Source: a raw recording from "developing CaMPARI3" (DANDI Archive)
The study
CaMPARI is a fluorescent calcium sensor that violet light converts permanently from green to red while calcium is high. It also dims reversibly on binding calcium, the opposite sign to GCaMP. The authors expressed CaMPARI1 and candidate variants in mice with viral vectors and compared them by two-photon imaging.

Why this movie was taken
It is one of many recordings comparing variants. Living mouse phpV8-4 (P60) carries CaMPARI1 variant 8, delivered by retro-orbital PHP.N virus. Visual cortex, 170 µm deep by the recording's name, 950 nm, during visual stimulation of unstored type and timing. Left: fluorescence. Right: same area, fall below each pixel's 85th percentile in this clip, in noise units (1 black, 10 white), so dimming appears white. Clip 0 to 59.6 s, 150 frames, 12 raw frames averaged in each (0.4 s); time zero is the excerpt's start. A 172-pixel crop of a 512-pixel field, enlarged 2-fold; no scale recorded. Crop and excerpt were placed to include the clearest local dip in the authors' traces, so not a random sample. Smoothed in time and space; no motion or bleaching correction stated. Mottle is noise; movement, bleaching, stray light or vessel shadows can also show.

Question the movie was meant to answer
Does this variant's fluorescence change in cortical cells during visual stimulation, and if so where and when?

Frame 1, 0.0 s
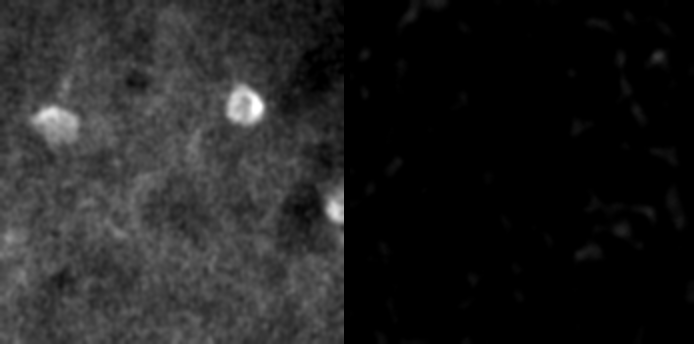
This is a tangential plane through the superficial visual cortex of a living mouse, probably layer 2/3 at this depth. Two cell bodies and part of a third, most likely neurons, express the CaMPARI1 variant strongly. One is brighter around its rim than at its centre, as expected if the sensor fills the cytoplasm and is largely kept out of the nucleus. Another appears to give off a thin process, probably a dendrite. The fainter haze around them is probably neuropil, the mesh of dendrites and axons, plus out-of-focus fluorescence; the dark patches may be vessels or unlabelled somata.

When a cortical neuron fires, voltage-gated channels admit calcium, and synaptic input can raise it locally in dendrites. In CaMPARI, calcium-bound calmodulin grips its partner peptide and dims the attached fluorophore until calcium is cleared. A visual response should therefore appear as a transient fall in fluorescence, and the experiment asks whether this variant reports one.

At the start, the somata are bright and the dimming map is almost empty, with only weak scattered flecks that do not outline a cell. Most sensor is thus near its brightest for this clip, consistent with low resting calcium, although later bleaching would also make early frames look bright.

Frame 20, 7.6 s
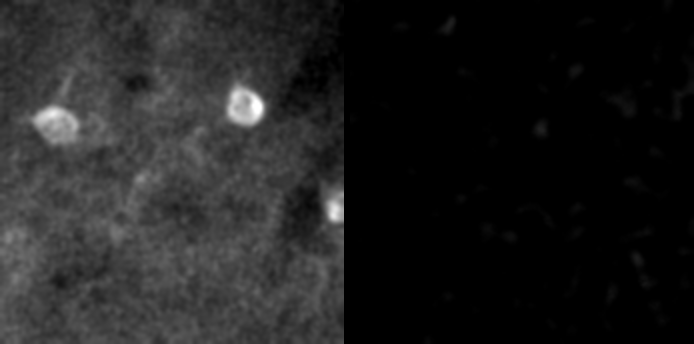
The neurons show no calcium response in these 7.6 s. Both complete somata and the partial one stay bright, and the flecks in the dimming map change place from moment to moment without ever filling a cell body or following a process, as noise would. Sensor in these cells is probably still mostly calcium-free. A few spikes could admit too little calcium to dim this variant measurably, and with stimulus timing unknown, this quiet could be either a gap between stimuli or a lack of response.

The cell with the thin process now also shows a paler centre inside a brighter rim, which supports cytoplasmic sensor largely kept out of the nucleus. Its process and some faint neurites in the neuropil sharpen and blur over about a second, without matching dimming. Slight tissue movement through the focal plane, plus noise, explains this better than calcium or growth. No steady fading is evident, so any bleaching is slow so far.

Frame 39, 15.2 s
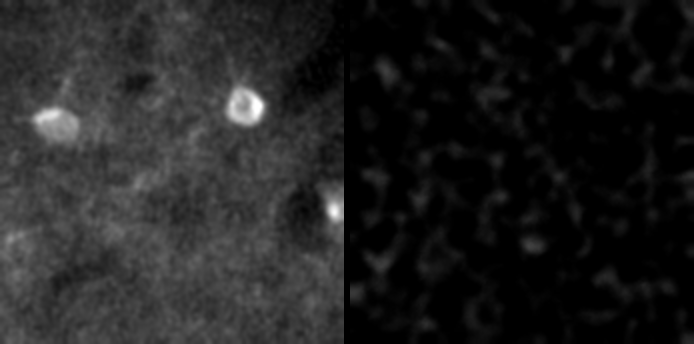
The whole plane, somata as well as neuropil, is now about 2% dimmer, while no neuron shows a calcium response of its own. Weak flecks in the dimming map grow more numerous from about 10 s, patchily at first, and by 15.2 s form a faint mesh over nearly the whole area. The flecks keep changing place, and none fills a soma or traces the process, so the mesh is probably noise riding on a small, shared fall in fluorescence.

Because both complete somata fade by about as much as the neuropil, a loss common to all the sensor, such as slow bleaching, is likelier than synchronous activity in axons and dendrites. Increased blood volume absorbing light or a slow focal drift could do the same. A focal shift has some support: the process looks fainter, and the rounder cell's nucleus stands out more clearly within its bright cytoplasm. The earlier absence of steady fading now holds less firmly; whether fluorescence recovers will help separate bleaching from reversible causes.

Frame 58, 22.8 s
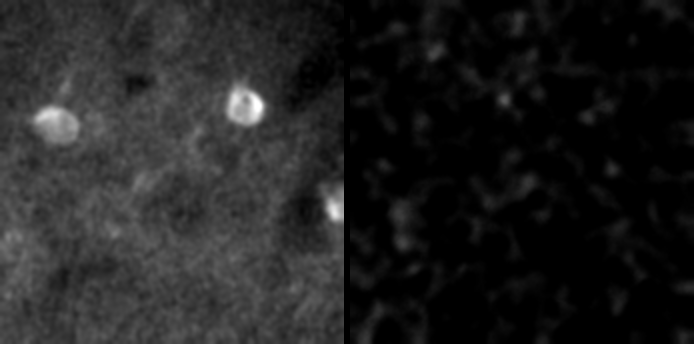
The neurons still show no resolvable calcium response. Both complete somata and the partial one remain bright, and at 22.8 s a few weak flecks overlap the rounder cell's edge without filling its cytoplasm or exceeding those in the surrounding neuropil. One noisy moment like this is not evidence of calcium entry, though it does not exclude a few spikes too weak for this variant to report.

The small shared dimming slows but does not recover: somata and neuropil now sit 2 to 3% below their level at the start. A one-way fade that slows, common to every labelled structure, fits bleaching or a slow drift of focus better than activity, which should come and go; another recording from this mouse fades in the same way. The mesh looks slightly denser around 17.6 s and a little sparser from about 20 s, but this is barely beyond the flicker. The thin process again sharpens and fades without matching dimming, which still favours slight tissue movement over a dendritic calcium signal.

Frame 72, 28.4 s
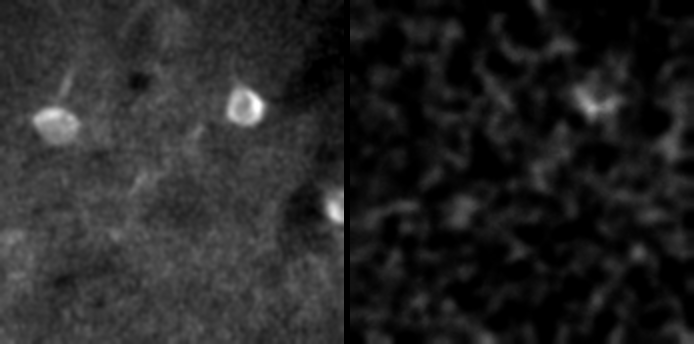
The rounder neuron now gives the first cell-associated dimming of the clip, a possible calcium response that begins in the wrong place for a simple one. Nothing stands out over its soma at 26.4 s, but patches join by 27.6 s and strengthen by 28.4 s into a crescent that runs across the nucleus and up toward both sides. Until 28.0 s the nuclear area loses about 5% of its fluorescence and the cytoplasm hardly any; by 28.4 s the upper cytoplasm has begun to fall too.

Calcium entering during a burst of spikes should dim the sensor-rich cytoplasm at least as much as the nucleus. This early phase fits a slight shift bringing more nucleus into focus, and indeed the paler nuclear area looks broader as both cells' processes sharpen. The fall now reaching the cytoplasm could be the start of calcium entry. An isolated fleck at this soma's edge at 23.6 s was gone by 24.8 s. The other complete neuron shows no matching dimming, while the neuropil mesh fluctuates and is denser again at 28.4 s. Whether the signal spreads through the soma and recovers will help decide.

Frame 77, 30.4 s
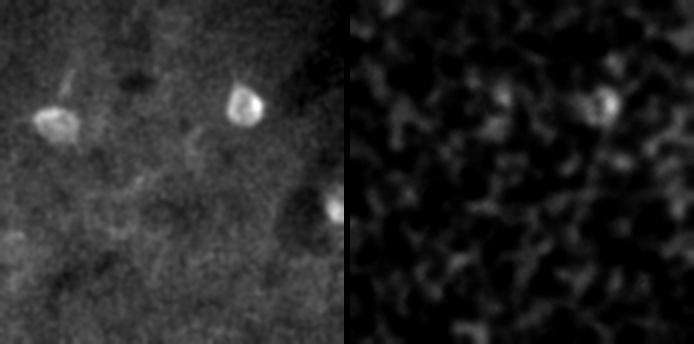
The rounder neuron's dimming spreads through its cytoplasm, strengthening the case for a calcium response. The crescent fills in by 28.8 s and becomes a ring around a weaker centre by 29.2 s, so the previously undimmed lower soma joins in. The cytoplasm is deepest at 29.6 s, about 6% below its resting level, while the nuclear area has partly regained its fluorescence. Calcium spreading through the cytoplasm, probably after a spike burst, would dim sensor in this pattern. More nucleus coming into focus no longer explains it well, because the nucleus becomes less distinct around 29.2 to 29.6 s.

The ring then becomes lopsided, strongest at 30.0 s along the edge facing away from the other complete soma, and the cytoplasm on the opposite side is back near rest by 30.4 s. Uneven calcium could do this, but so could tissue movement: this soma's outline grows more pointed toward its process, while the nearby dark spot widens and neurites change. The other complete soma barely changes. The partial soma dims weakly over part of its area at 30.0 to 30.4 s as it shifts slightly, little beyond its usual wobble. Uniform bleaching or light loss would not single out one cell this way.

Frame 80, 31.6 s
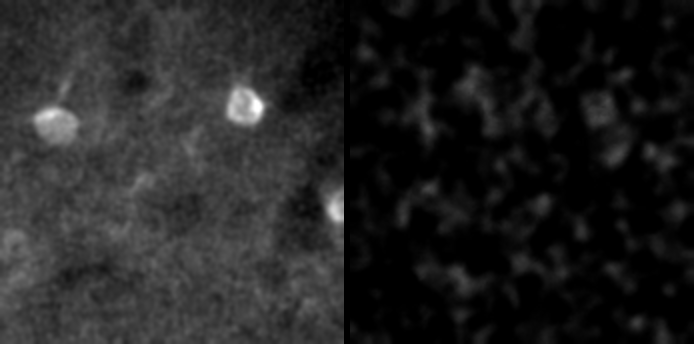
The rounder neuron is now recovering, as expected if calcium is being cleared and the sensor is releasing it. Its dimming evens out into a nearly complete ring at 30.8 s, weakens across the whole soma at 31.2 s, and is close to the neuropil flicker by 31.6 s. From the deepest point at 29.6 s the return takes about two seconds, and the episode about four. Pumps and exchangers, in the plasma membrane and endoplasmic reticulum, would probably do the clearing; the sensor's own unbinding may set part of the pace, since the original CaMPARI1 releases calcium slowly [PMC6202339]. Such reversal rules out bleaching as the main cause.

The lopsidedness at 30.4 s was probably movement added to a soma-wide fall, since the ring outlasts it. The nucleus grows more distinct as the dimming fades, the opposite of what more nucleus in focus would produce. Movement is not excluded, though: the soma loses its pointed outline, the nearby dark spot narrows again and the neuropil mesh thins over the same second. The other neurons still show no comparable signal.

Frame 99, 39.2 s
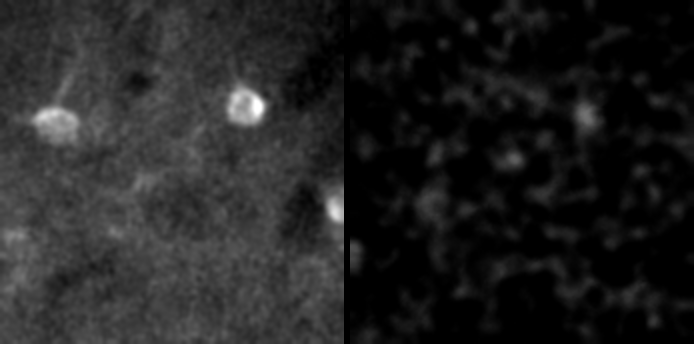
The rounder neuron's recovery is nearly complete, and for most of this interval it returns to rest. Its soma-wide dimming is gone by 32.8 s and no ring returns through 38.0 s, so most of its sensor has probably released calcium, as expected if clearance has outpaced entry. It settles about 1% below its level before the episode, which residual calcium, slow fading or a slightly different focus could explain.

At 39.2 s a compact patch appears on this soma's edge facing the other complete neuron. It could be the start of new calcium entry, but it is one-sided, the soma sits slightly farther away from that side, and both cells' processes are sharper, so tissue movement explains it at least as well. Spread around the cytoplasm would favour calcium.

The other complete neuron has only a small fleck over its soma at 38.0 s, gone by 39.2 s, which is not a convincing response. The neuropil dims beside the nearby dark spot from about 35.2 to 38.0 s. If that spot is a vessel, slight movement or a change in its calibre could do this without neuronal activity.

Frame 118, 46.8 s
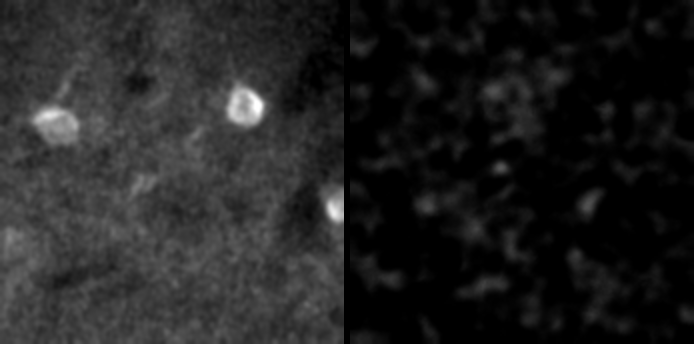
The rounder neuron stays at rest, with no second calcium response about 15 s after the first. The patch on its edge at 39.2 s is gone by 40.4 s without spreading around the cytoplasm, so it was probably movement or noise rather than the start of calcium entry. The soma then stays bright around its paler nucleus and no ring forms, as expected if most of its sensor remains calcium-free. The other complete neuron also shows no soma-wide dimming. A faint fleck at the partial soma's edge at 44.4 s has gone by 45.6 s.

The most persistent weak dimming lies in neuropil around the small dark spot between the two complete neurons, falling on one side at 41.6 s and the other at 43.2 s, then spreading diffusely. Switching sides fits slight displacement of the spot, perhaps a vessel, better than sustained local activity. With stimulus timing unknown, one episode in one cell cannot yet be called a visual response.

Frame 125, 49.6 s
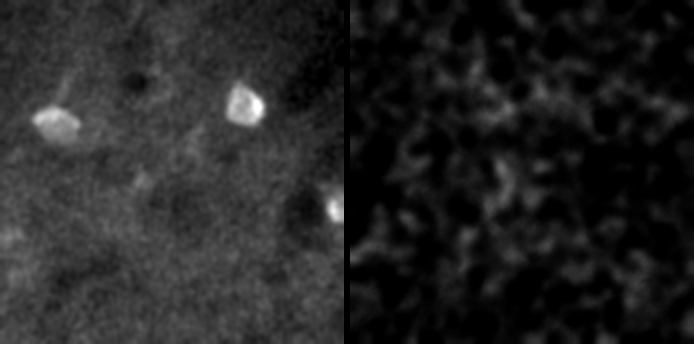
The rounder neuron remains at rest, and its behaviour now strengthens the case that its earlier episode was calcium. By 49.6 s its soma has again taken on the pointed outline seen around 30.4 s, and the dark area beside the partial soma is more sharply defined, so the tissue has probably shifted slightly through the focal plane. This time no ring of dimming forms around the nucleus, so a similar change of outline need not produce a soma-wide fall. The two shifts may not be identical, so movement is weakened rather than excluded. The other complete soma looks flatter but does not dim as a whole, nor does the partial one.

A weak, curved streak of dimming appears in the neuropil between the complete neurons from 48.8 s and lengthens by 49.6 s. It lies beside a short neurite that has shrunk from a streak to a spot. Calcium entering a dendrite or axon could do this, but the neurite slipping out of focus is more likely.

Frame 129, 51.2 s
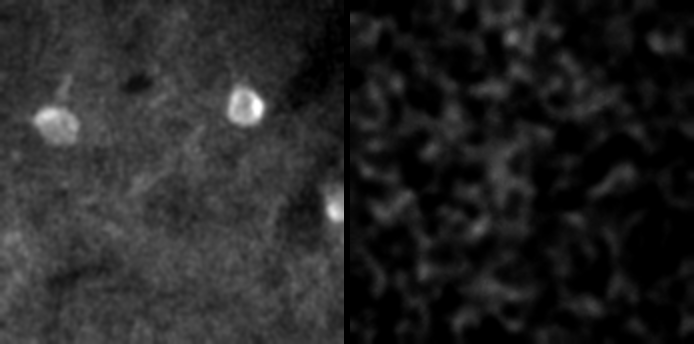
The tissue appears to be moving back toward its earlier position, while all three neurons remain without a calcium response. Over about a second the rounder soma loses its pointed outline, and by 51.2 s its cytoplasm again rings a paler nucleus. It does not dim as a whole in either direction of this shift, which further weakens movement as the explanation for the episode at 28 to 31 s. The dark spot between the complete neurons widens now, though, whereas earlier it widened as the soma became pointed, so the two movements are not exact repeats.

The neurite that had shrunk to a spot lengthens again into a streak from 50.4 s, too quickly for growth and as expected if it re-enters the focal plane. The curved dimming beside it breaks up by 50.4 s, supporting focus over calcium entry. A diffuse patch crosses the area at 51.2 s without following the neurite, and is probably noise or weak neuropil fluctuation.

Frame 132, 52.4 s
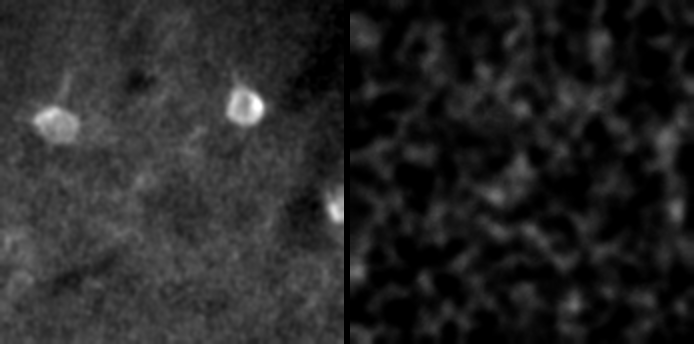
All three neurons still lack a convincing calcium response, and the tissue has probably shifted through focus again rather than settling back. Both complete cells' processes become thinner and clearer, while the dark spot between the cells shrinks. The long neurite between these cells, restored a second ago, breaks into short pieces from 52.0 s, too fast for real retraction.

The diffuse patch seen near this neurite at 51.2 s persists, rounder at 51.6 s and lower and more compact by 52.4 s, so it may be less random than suggested, although temporal smoothing also makes noise linger. By 52.4 s it lies where the neurite has faded, which favours loss of focus over calcium entry.

Faint flecks overlap the rounder soma without closing into a ring. A patch meets the partial soma's edge at 52.4 s as its outline narrows, which movement would explain; spread through its cytoplasm would favour calcium.

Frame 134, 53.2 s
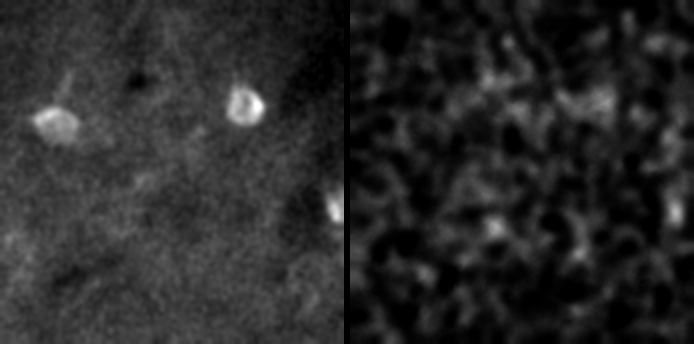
The rounder neuron may be starting a second calcium response, though this is not yet secure. Dimming reaches its upper soma at 52.8 s and overlaps much of the cell by 53.2 s. Calcium entering during new spikes would begin this way. The map also covers the middle of the soma, but the new loss is cytoplasmic: from 52.0 to 53.2 s the cytoplasm falls about 4% while the nuclear area stays level, so the nucleus becomes less distinct, the opposite of what more nucleus in focus would produce. The dimming continues, however, into neuropil on the side facing the other complete cell, and the neuropil as a whole is beginning to dim slightly. A ring that deepens beyond this shared fall and then recovers would favour calcium.

The partial soma's patch brightens but stays at its inner edge as this soma shifts away from the adjoining dark area, which still favours movement. The other complete neuron does not dim as a whole.

In the neuropil, the patch that lingered at 52.4 s fades while a separate compact one strengthens below it, with no neurite clearly matching it; noise or slight movement is likelier than a travelling signal.

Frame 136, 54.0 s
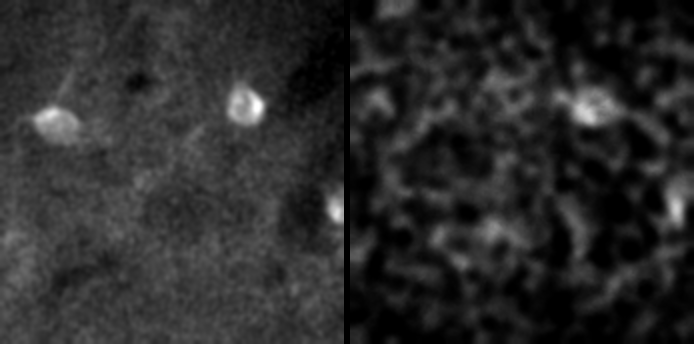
The rounder neuron is probably having a second calcium response, about 25 s after the first began. Its dimming spreads from the upper soma into the lower cytoplasm by 53.6 s and strengthens by 54.0 s to cover nearly the whole cell, weaker near the centre and strongest on the lower side facing the other complete neuron. The cytoplasm is now about 7% below rest, slightly deeper than in the first episode, while the nuclear area has lost little since the dimming began. Calcium building up in the cytoplasm, probably during a spike burst, would dim the sensor this way.

This time the fall is not confined to one cell. The neuropil loses about 1% across the plane and the other complete soma about 2%, so a focal shift or light loss shared by the tissue accounts for a small part of the dip. Movement adds doubt too: the soma is becoming pointed again and the neurite between the complete cells sharpens, although a similar outline at 49.6 s came without soma-wide dimming. The dark area beside the partial soma is about a tenth wider, perhaps a dilating vessel or a different plane through it, and that soma is shifted away from it, so its strong inner-edge dimming fits displacement better than calcium. Recovery would strengthen the calcium reading in the rounder cell.

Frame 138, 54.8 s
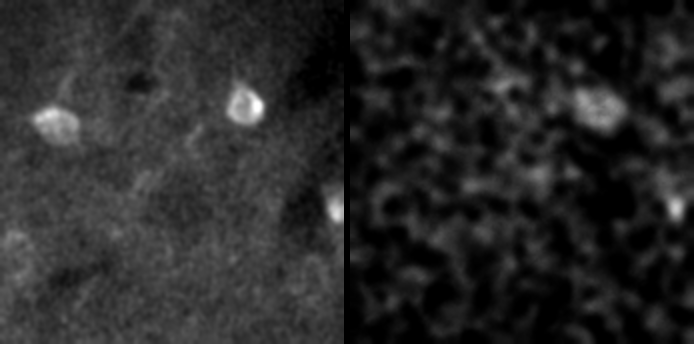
The rounder neuron still appears to hold raised calcium, but its second episode has probably passed its peak. The strong dimming on its lower side persists through 54.4 s and evens out by 54.8 s, when a weaker but still clear signal covers the whole soma. This would fit calcium evening out through the cytoplasm while clearance begins to exceed entry, though one modest weakening is not yet recovery.

Movement continues alongside it: the soma grows pointed, its process emerges, neurites sharpen and a faint ring-shaped cell appears far from the bright somata. The dimming now includes the nuclear area almost evenly, so movement may contribute, although light from cytoplasm above and below the nucleus could also blur a ring.

The neuropil mesh thins at the same time as the soma recovers, so the two pass their peaks together and a small part of the soma's dip is shared with the tissue. The soma's fall is several times larger than the neuropil's, however, which a general loss of light would not produce. The partial soma's dimming shrinks to a compact patch, still suggesting displacement, and the slight dimming of the other complete neuron is fading.

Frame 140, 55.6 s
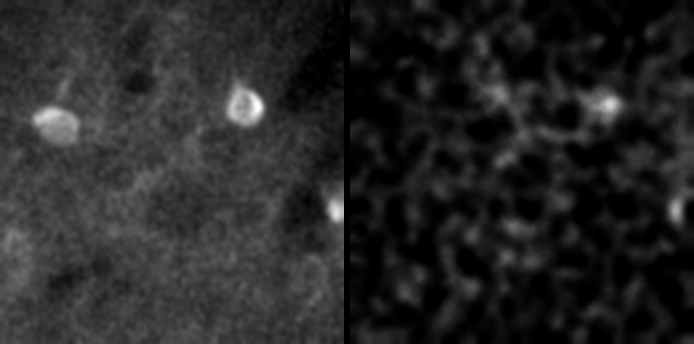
The rounder neuron is now about halfway back toward rest, which supports a second calcium response followed by clearance. Dimming withdraws from the side facing the other complete neuron and weakens in the lower cytoplasm by 55.2 s, and is faint on the facing side by 55.6 s. This comes about three seconds after onset, similar in pace to the first episode. The slight neuropil dimming and that of the other complete neuron lift over the same second, so part of the recovery is shared with the tissue.

Recovery is uneven, however: a compact patch on the edge facing away from the other complete neuron strengthens while the rest fades. Calcium normally evens out across a small soma quickly, so this patch is more likely a slight shift of the cell's edge or focus than a lasting local calcium pool. The first episode was also lopsided on this side, so movement probably contributes to both.

The neurite between the complete cells fades as a weak arc of dimming appears nearby, which again suggests loss of focus. The partial soma's patch stays at its inner edge.

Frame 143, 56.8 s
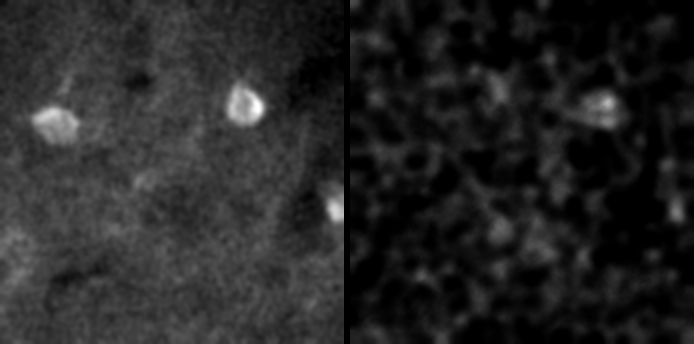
The rounder neuron's recovery stalls about halfway. Its average dimming hardly changes from 55.6 to 56.8 s, but it is redistributed: the compact patch on the edge facing away from the other complete neuron weakens from 56.0 s, while the lower cytoplasm dims again around 56.4 s. By 56.8 s two moderate lobes cover much of the cell. Further spikes admitting calcium before the last load was cleared could hold the signal here.

Movement is a strong rival. The nucleus becomes less distinct, the soma grows more pointed, and a long, faint neurite emerges beside the dark area near the partial soma, too quickly for growth. A shift in position among regions without a change in the total suits a moving focal plane, although the similar outline at 49.6 s brought no soma-wide dimming.

The arc in the neuropil is gone by 56.8 s, so it was probably focus or noise. The partial soma's patch weakens at its inner edge as its outline shifts, and the other complete neuron is undimmed. The second episode remains less secure than the first until it fully reverses.

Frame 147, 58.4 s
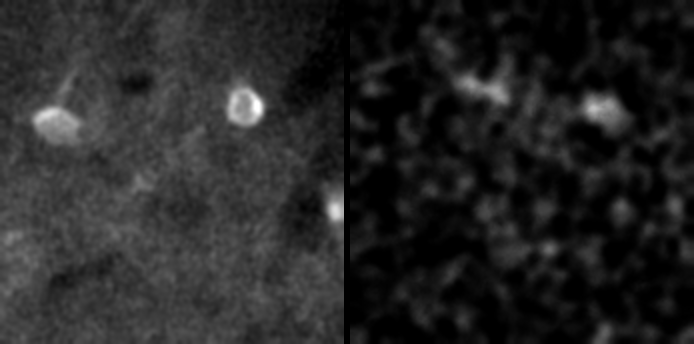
The rounder neuron's dimming now looks less like calcium and more like movement. The two lobes merge into a compact patch by 57.2 s, which strengthens over the upper and middle soma through 58.0 s, then weakens slightly by 58.4 s. Meanwhile the lower cytoplasm clears, the nucleus becomes paler and sharply ringed, and the patch spills past the edge facing away from the other complete neuron. A soma-wide calcium rise should dim the cytoplasmic ring more evenly; more nucleus in focus plus a small sideways shift explains this better. My suggestion at 56.8 s of renewed spiking is therefore weaker, though residual calcium may still be mixed in.

Tissue movement has independent support: the other complete neuron's process lengthens too quickly for growth, the neurite beside the partial soma fades, and the dark spot, perhaps a vessel, widens with dimming directly over it. The partial soma's patch nearly disappears, and the other complete neuron stays undimmed. The second episode still lacks full recovery.

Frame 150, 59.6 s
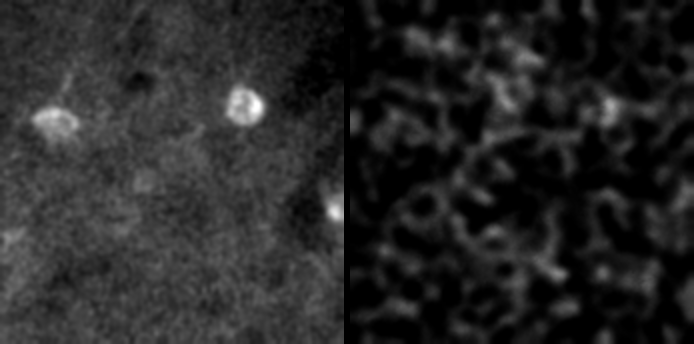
The rounder neuron's late dimming clears from its centre, but its cytoplasm has not fully recovered about seven seconds after onset. The patch over its upper and middle soma weakens by 58.8 s and breaks up by 59.2 s, leaving dimming mainly on the edge facing away from the other complete neuron and in the lower soma. The part that vanishes is over the nuclear area, which brightens by nearly a tenth as the nucleus blurs; the cytoplasm stays about 3% below rest. Tissue movement through focus therefore explains this last change better than calcium clearance, as the other complete neuron's process also fades and the dimming over the dark spot shifts to one side. Residual calcium may still be mixed in.

The other complete soma and the partial one also dim slightly at 59.6 s, when the neuropil mesh sharpens into curved strands, one near the fading neurite. Loss of focus or noise, with less smoothing possible at the clip's end, is likelier than synchronized activity.

The reversible dimming of the cytoplasm at 28 to 32 s therefore remains the best evidence that this variant reports calcium here. The second episode is probably mixed with movement, and the other two neurons show no convincing response. Without stimulus times, neither episode can be called visually evoked.

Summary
Neurons in superficial visual cortex carry CaMPARI1 variant 8 in their cytoplasm, mostly outside the nucleus. Spiking admits calcium through voltage-gated channels; calcium-bound calmodulin then grips its partner peptide and dims the fluorophore until pumps and exchangers clear the calcium. Two complete somata and one partial soma stay bright at first, consistent with low resting calcium. Over the first 20 s somata and neuropil alike fade by 2 to 3%, then level off without recovering, which fits bleaching or slow drift better than activity.

At 27.6 s the rounder neuron begins to dim. A crescent first crosses its nucleus, probably a focal shift; from 28.8 s the fall spreads through the cytoplasm, reaches about 6% at 29.6 s and is nearly gone by 32.0 s, as expected for calcium entry and clearance. The cell rests for about 20 s, then dims again from 52.8 s. The cytoplasm is about 7% down at 54.0 s, while the neuropil and the other complete soma dip by 1 to 2%. It recovers about halfway by 55.6 s, then becomes patchy and is still about 3% low at 59.6 s, with movement mixed in. Neither other neuron shows a convincing calcium response, and neurites appear and vanish too quickly for growth.

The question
The movie answers this partly. Fluorescence changes in one of three bright neurons, and the fall is in the direction expected for calcium binding. The best evidence is the ring at 29.2 to 31.6 s, which fills the cytoplasm and recovers. Frames at 53.2 to 54.8 s suggest a second response, since the cytoplasm falls while the nucleus loses little; its small shared component and its uneven, incomplete recovery make it less secure. At 49.6 s the soma takes a similar pointed outline without dimming, and both falls are larger than focus changes elsewhere in the field predict, which weakens movement as their cause but does not exclude it. Neuropil shows no convincing local response. Falls of 6 to 7% are somewhat smaller than the median peak of about 10% reported for CaMPARI1 in V1 during gratings [PMC9871923], though measured differently. Without stimulus times, neither episode can be called visually evoked, and a clip chosen for its dip cannot show how often such responses occur.

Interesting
1. Only the rounder neuron dims strongly throughout its cytoplasm. Neighbours may differ in visual tuning, in cell type or in how well the sensor reports their spikes. The selectivity is clear in the first episode, less so in the second, and three cells are few. Repeated gratings with logged times and simultaneous electrical recording would test this.

2. The rounder neuron's two episodes begin about 25 s apart, and the first lasts about four seconds. This could reflect a repeating stimulus, spontaneous bursts or brain-state changes; related CaMPARI work used 4 s gratings separated by 4 or 8 s of gray [PMC9871923], but this mouse's protocol is not stored, and two events make any rhythm a guess. Aligning many trials to stimulus, pupil and locomotion would separate these, and paired spike recordings would show how much sensor kinetics stretch each event.

3. The dark area beside the partial soma widens by about a tenth around 53 to 55 s while that soma shifts away from it, just as the rounder neuron dims again; the small dark spot between the complete neurons also changes shape. These may be vessels changing calibre and displacing tissue, or merely tissue moving through focus. Displacement of the partial soma is well supported; the vessel reading is uncertain. A plasma dye, fast volumetric imaging and a calcium-insensitive second fluorophore would test both, and would also check the second episode.

